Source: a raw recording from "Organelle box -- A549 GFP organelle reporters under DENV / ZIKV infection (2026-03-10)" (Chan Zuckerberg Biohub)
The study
Live A549 human lung adenocarcinoma cells, each well carrying one GFP-tagged organelle marker, were imaged in 3D every 6 h on a spinning-disk confocal, in two uninfected wells, one Dengue-virus well and one Zika-virus well. The collection pairs organelle reporters with label-free phase across these conditions.

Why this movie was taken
It is one field of the Zika well D2, one of 16 fields with this marker, and was not chosen for what it shows. Left panel: GFP-tagged H2BC21, a chromatin marker, as a maximum projection that may not span the cells' whole depth (reduced in size, gamma 0.7, fixed contrast; the brightest parts can saturate). Right panel: the same field in label-free phase, reconstructed from brightfield, one plane. Scale 0.353 µm per pixel. Only 4 frames, at 0, 6, 12 and 18 h after the first; filming began an unstated few hours after virus was added, and no dose is given. No channel reports which cells are infected. Cells can move, divide or detach unseen between frames. Bleaching, drift and focus were not corrected. Fields of one well may overlap and are not independent replicates.

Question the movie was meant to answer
Do chromatin, nuclear shape, cell shape or cell number change over 18 h in a Zika-exposed well, and how does this compare with uninfected and Dengue wells?

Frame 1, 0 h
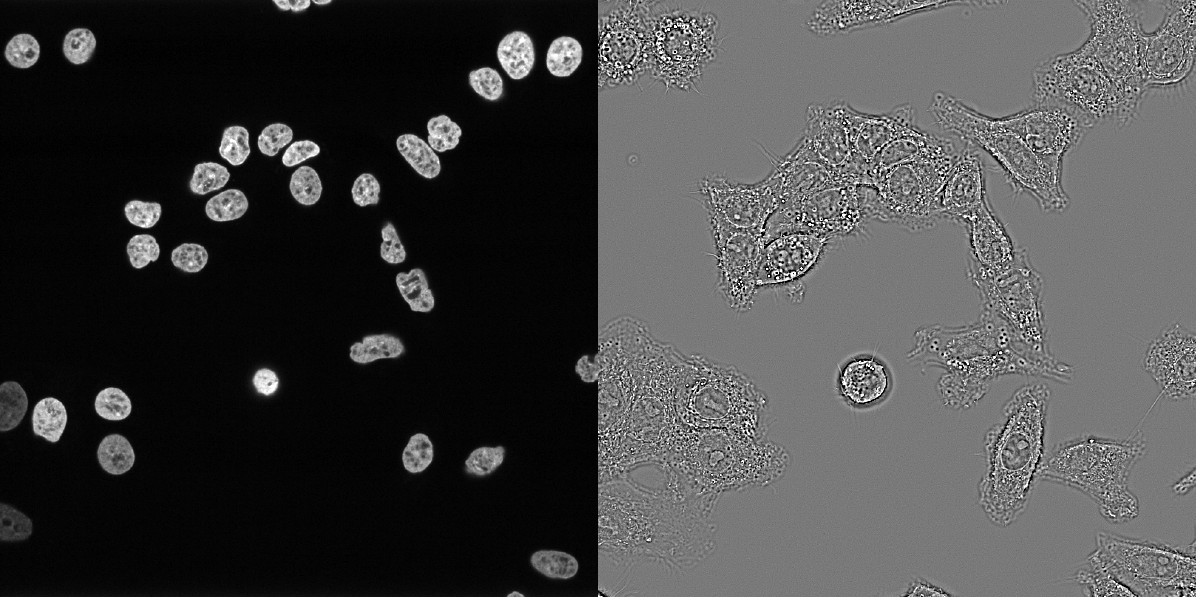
These A549 lung epithelial cells carry GFP on H2BC21, a core histone H2B packed into nucleosomes, so the signal maps how densely DNA is folded. In interphase, H2B marks open chromatin weakly and heterochromatin strongly, and is sparse in nucleoli. In mitosis it condenses into compact chromosomes. Zika, by contrast, copies its RNA in the cytoplasm on remodelled ER membranes, often beside the nucleus. In other infected cells these membranes can press on and indent the nucleus, and late infection can kill the cell. The experiment asks whether such effects reach chromatin, nuclear shape, cell shape or cell number.

At this point, some hours into exposure, nearly all cells look attached and in interphase. They spread in islands and a curved chain with open substrate between them, and their nuclei show dark nucleoli, mottled chromatin and a brighter rim. Several nuclei in the chain are lobed, notched or elongated, one with slit-like dark bars that are probably folds or nucleoli. Uninfected A549 nuclei can also be irregular, so this is not evidence of infection. One isolated cell has rounded up around a small, dense nucleus with dark spots still inside and no visible chromosome arms. It may be dying, poorly attached or near division. Dimmer nuclei at the edge probably express less reporter.

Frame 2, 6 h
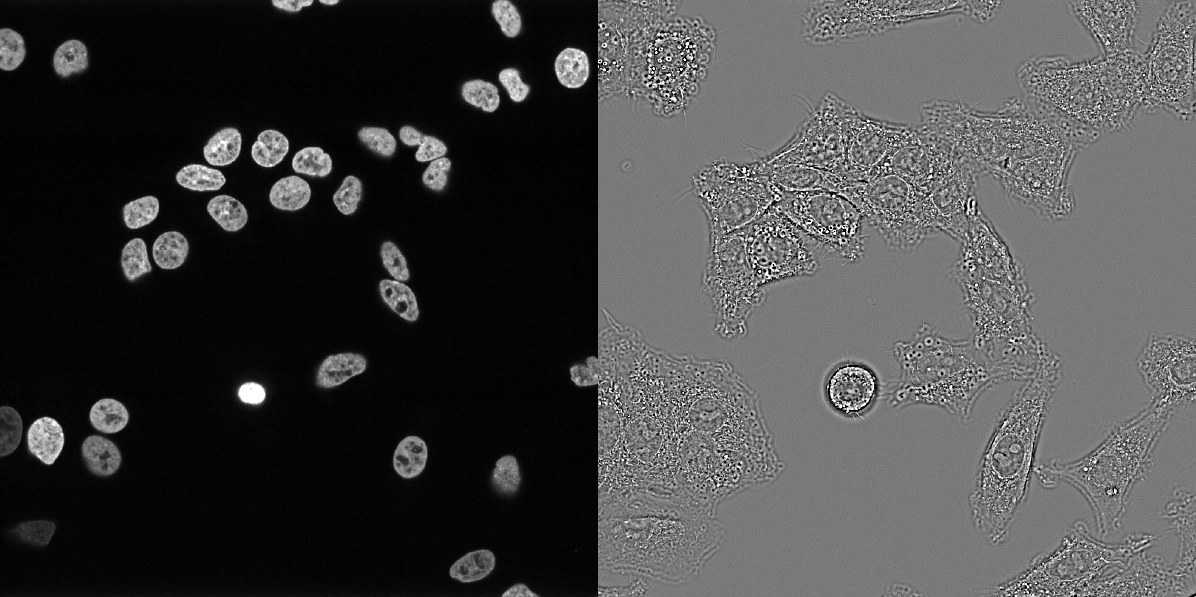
The epithelium is already dividing. In the upper-right group, one large nucleus of about 210 µm² at 0 h is replaced by two of about 115 and 125 µm², each with roughly half its H2B, as expected if replicated chromatin was shared between daughters in an unseen mitosis. At the chain's upper end, where two nuclei lay, there are at least three, one made of two lobes joined by a narrow neck. An unseen division probably added one there too, though migration could mimic it.

The isolated round cell has not divided. Its nucleus keeps about the same projected area but now exceeds the display range, so its dark spots are nearly lost; the brightening could come from denser chromatin, more DNA, or more of the nucleus lying in the imaged depth. Its edge is smooth, no chromosome arms show, and the cell has neither shrunk nor blebbed. It may be a living, poorly attached cell in interphase or an early dying one; normal mitosis usually takes about an hour, so it has not simply been in an ordinary mitosis since 0 h. Nothing ties this one cell to Zika.

The other cells stay spread and in interphase, and they reshape their nuclei as they move. The chain nucleus with slit-like bars is now probably the smooth oval with two large, round nucleoli, so notches and folds can be reversible, as expected when cytoskeletal tension shifts. Chromatin shows no field-wide collapse, and there is no clear cell loss.

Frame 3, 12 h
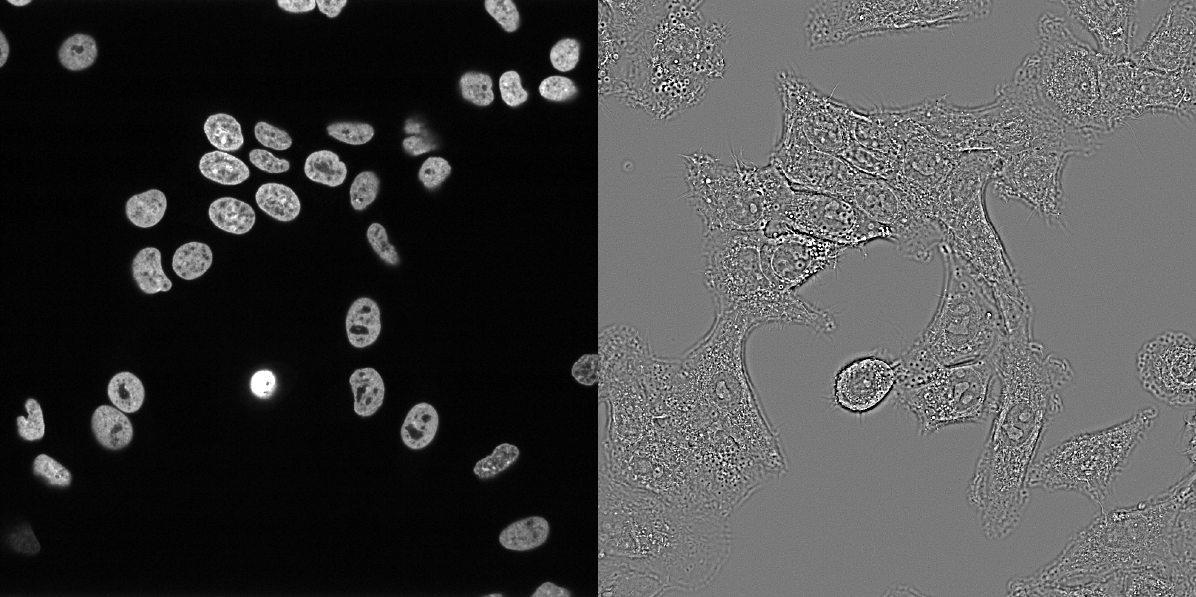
Most of the epithelium is still growing and migrating. In three places (the upper cluster, the lower-left island and the upper-right group), a single nucleus at 6 h is replaced by two smaller ones of similar size and texture. In each, the pair's H2B adds up to about that of the lost nucleus, split nearly in half. The likeliest explanation is that these cells divided unseen, meaning that at least some cells in this exposed well still complete mitosis; unresolved migration could mimic some pairs. Whether any of them are infected is unknown.

Interphase chromatin stays mottled around distinct nucleoli. One left-hand nucleus is now strongly indented with a small bud, while the two-lobed nucleus at the chain's upper end has become blurred and broken up, either leaving the imaged depth or fragmenting. The lower-left island extends a sheet that joins the upper cluster.

The round cell still has not divided, but it is not shrinking. It has grown from about 16 to 19 µm across and lengthened toward its neighbour, which it now touches. Its nucleus has enlarged too, keeps a smooth edge and again shows small dark holes, possibly nucleoli, with no chromosome arms. Growth with an intact outline and no blebs argues against a pyknotic, shrinking cell, and the smooth nucleus gives no sign of mitotic arrest. A living cell that is loosely attached and growing in interphase fits best, although much of its chromatin is too bright for the display to show its texture.

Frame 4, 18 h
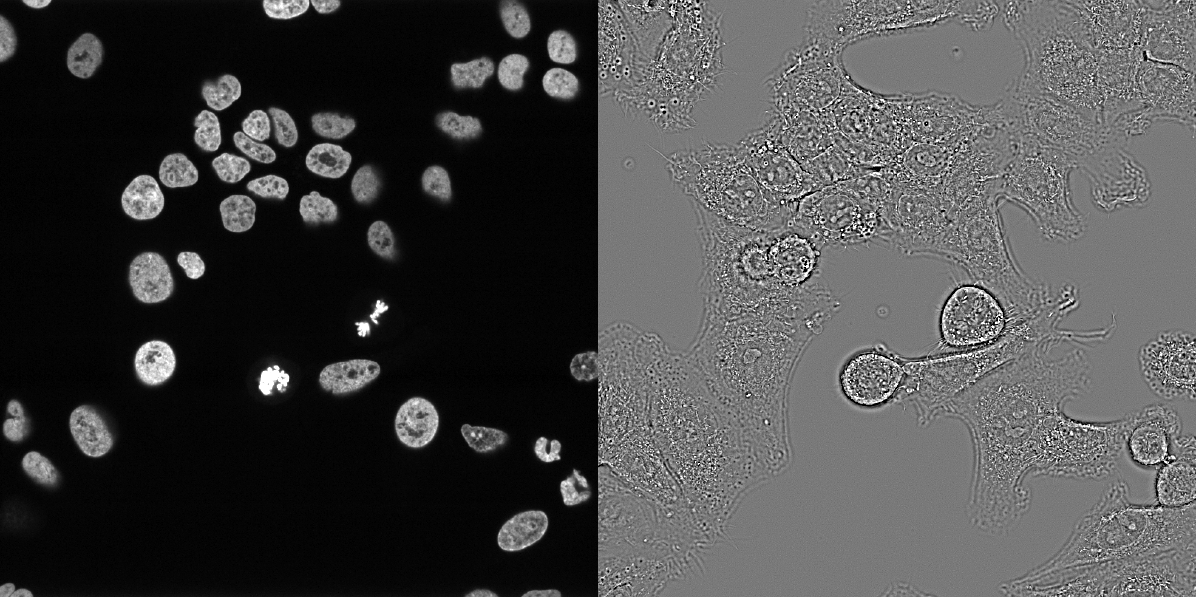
Mitosis is now directly visible. In the chain, the cell that probably held the oval nucleus with two large nucleoli has rounded up to about 22 µm, and its H2B-GFP is resolved into chromosomes. They lie in two groups about 10 µm apart, with some chromatin between them. This may be anaphase with a lagging chromosome or bridge. However, the arms fan outward instead of trailing toward the middle and the cell has not elongated, so prometaphase with chromosomes still scattered fits as well. A segregation error therefore cannot be claimed. At the lower right, two small rounded cells with folded nuclei are probably new daughters, though they may have come from beyond the edge. The upper cluster has gained about four mostly smaller nuclei, best explained by unseen divisions plus migration. Elsewhere seven interphase nuclei now exceed 200 µm², against two at 12 h, and several also carry more H2B, probably because these cells have replicated their DNA, though flattening may add to it.

The long-rounded cell's smooth nucleus has resolved into chromosome-sized clumps. In a cell that grew beforehand and still has an intact, unblebbed outline, late entry into mitosis (prometaphase) fits best; nuclear fragmentation remains possible. The blurred two-lobed nucleus probably reappears intact nearby, favouring a depth change.

On the left, one rounded cell contains a small, bright nucleus, either dying or newly divided. Overall, proliferation continues without field-wide chromatin collapse, but neither infection nor a Zika effect can be assigned from this field.

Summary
These A549 cells pack DNA with GFP-tagged H2B, so the signal follows chromatin from mottled interphase to condensed chromosomes, while phase shows adhesion and spreading. At 0 h nearly all cells are spread and in interphase. Through 6 and 12 h they crawl, join islands and reshape their nuclei, some of which lose or gain notches as the cells move. Unseen divisions are likely from the first interval: by 6 h one nucleus, and by 12 h three more, are each replaced by two with about half the H2B. At 18 h a chain cell has rounded up in mitosis, two small rounded cells are probably new daughters, and the upper cluster is more crowded. Nuclei rise from 33 to about 45, edge nuclei included, so division and immigration both may contribute. One cell is round in all four frames; it grows from about 16 to 19 µm with a smooth, compact nucleus, then shows chromosome-sized clumps at 18 h, most likely a loosely attached cell entering mitosis. Interphase chromatin elsewhere keeps its mottling and nucleoli.

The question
Partly answered. Cell number rises about 1.4-fold over 18 h, most from 12 to 18 h. Cell shape changes through migration, joining of islands and more rounding at 18 h. Nuclear shape varies at every time, without a clear field-wide trend. Chromatin condenses into chromosomes in one or two cells at 18 h, and no general collapse or loss appears. For comparison, automatic counts rise about 1.5- to 1.8-fold in three uninfected fields, 1.6-fold in one Dengue field and 1.5-fold in another Zika field. Lobed or notched nuclei are no commoner here than in the uninfected fields, which also contain mitoses and a cell that stays round for 18 h. So nothing here stands out as a Zika effect, but single fields with different starting densities cannot establish or exclude a modest one. In other work, Zika at low dose did not reduce coverage by wild-type A549 cells over six days (PMC7349056). Without dose or an infection marker, normal-looking cells may be uninfected, and effects later than 18 h would be missed.

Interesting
1. The long-rounded cell's H2B mass resolves into clumps after at least 12 h as a smooth, compact nucleus. Its growth and intact outline favour late entry into mitosis over long mitotic arrest or nuclear fragmentation, but display saturation hides its chromatin texture at 6 and 12 h. Imaging every 5–10 min with phospho-histone H3, cleaved caspase-3 and viral envelope staining would settle it.

2. About five cells are rounded at 18 h, against one at earlier times, and the chain cell's chromosomes lie in two groups with chromatin between. This could be anaphase with an error or an ordinary prometaphase; an uninfected mitotic cell shows a similar two-group pattern. Zika raises abnormal mitoses, including lagging chromosomes, in neural progenitors (PMC5180086), but one still image cannot test that here. On the left, one rounded cell's small, bright nucleus may be dying. Score mitoses, errors and deaths in matched wells.

3. Some cells, at the upper left and in the upper cluster, hold prominent vesicle-like granules around their nuclei from 0 h. These may be lipid droplets, lysosome-related bodies or vacuoles. Zika causes vacuolation in other cells, but similar granules occur in uninfected cells of this experiment, so they are not evidence of infection. Test with lipid, LAMP1 and double-stranded RNA staining.

